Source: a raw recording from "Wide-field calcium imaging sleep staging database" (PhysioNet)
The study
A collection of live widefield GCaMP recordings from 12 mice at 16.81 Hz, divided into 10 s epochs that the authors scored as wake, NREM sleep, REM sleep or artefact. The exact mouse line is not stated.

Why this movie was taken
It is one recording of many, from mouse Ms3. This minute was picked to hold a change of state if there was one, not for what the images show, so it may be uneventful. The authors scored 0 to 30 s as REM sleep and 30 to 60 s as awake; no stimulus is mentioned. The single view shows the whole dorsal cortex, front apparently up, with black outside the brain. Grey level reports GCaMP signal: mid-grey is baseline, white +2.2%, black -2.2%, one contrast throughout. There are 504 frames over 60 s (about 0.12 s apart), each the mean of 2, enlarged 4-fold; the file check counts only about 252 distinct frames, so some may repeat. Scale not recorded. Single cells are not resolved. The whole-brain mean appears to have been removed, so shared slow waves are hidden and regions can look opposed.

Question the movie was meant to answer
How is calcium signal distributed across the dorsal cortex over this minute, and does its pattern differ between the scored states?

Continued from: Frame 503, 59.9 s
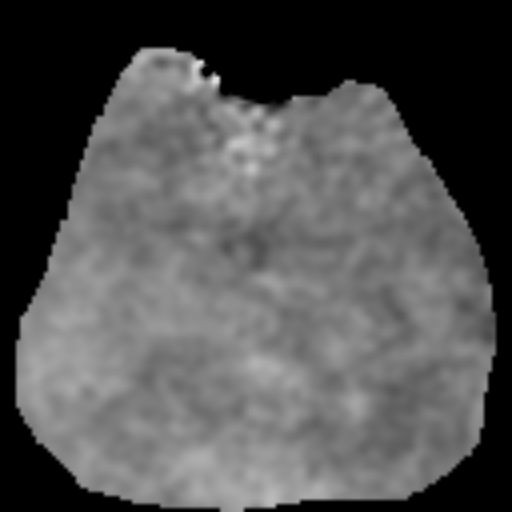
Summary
Cortical neurons admit calcium when they fire, so GCaMP reports pooled regional activity, which thalamic, callosal and corticocortical links coordinate and neuromodulators bias. In scored REM (0 to 30 s), retrosplenial, parietal and visual areas stayed above baseline on both sides while medial motor cortex stayed below it, a difference averaging about 1.4%. This bias waxed and waned, easing between about 6 and 9 s, near 16.5 and near 22 s, and strengthening near 11.7 and 19.3 s and most of all from 26.8 to 29.3 s. Cholinergic or thalamic drive probably sustains it. The posterior signal dropped within about a second around 29.5 s, rebounded at 31.5 s, and the contrast then declined in steps until about 40 s, with a momentary flattening at 35.8 s. The hindmost midline strip, low in REM, turned positive from 31.4 s and stayed so. Later wake showed weaker, briefer patterns: a lateral somatosensory tilt (from 41 s, at left until 47 s), central dips with slightly raised motor areas (50.1 and 56 to 57 s), a motor dip (57.9 to 58.9 s) and near-evenness at 59.9 s. Sharp edge and vessel changes, especially at 53.0 s, probably reflect movement or blood.

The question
The movie answers in part. Calcium signal was unevenly distributed, and its pattern differed between the scored states mainly in strength and persistence: the front-to-back difference never left the posterior side in REM and averaged near zero after 40 s. The same mouse's second REM-to-wake recording repeats this, including a fast drop followed by a decline to about 40 s, although the drop there starts several seconds before the scored boundary. The pattern is not unique to REM: weaker or briefer posterior-over-motor episodes appear in scored NREM in two other recordings of this mouse, and here at 36.7 and 58.9 s in wake. Mean removal hides shared activity and can manufacture opposition, blood and movement contaminate the signal, and two transitions in one mouse without behaviour cannot establish a state signature.

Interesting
First, posterior activity in REM waxed and waned over several seconds, with a quick surge at 26.8 s. Other mice show intermittent retrosplenial and visual activation, stronger in phasic REM (PMC9653484), which could explain this; I am confident of the swings but not of their cause. Haemodynamically corrected GCaMP with an acetylcholine sensor, electroencephalography and eye tracking would test it.

Second, probable primary visual cortex at left lay below its medial and posterolateral surround through most of REM, by roughly 0.2 to 0.55% whether drive was weak (21.8 s) or strong (27.0 s). It seems to follow the same drive with an offset. Confidence in its meaning is low, because the areas are unmapped and the right hemisphere did not match. Retinotopic mapping and more REM bouts would test it.

Third, after the fast drop near 29.5 s the contrast took about ten seconds to disappear, and the fine vessel-like detail faded along with it. The fast step may be firing, and the slow tail partly blood volume, which falls within seconds when mice wake from REM (PMC7758068); alternatively, cortex leaves REM in steps, and vessels merely shade a fading neuronal signal. Confidence is low; simultaneous haemoglobin imaging, muscle recording and pupil video over many awakenings would separate these.

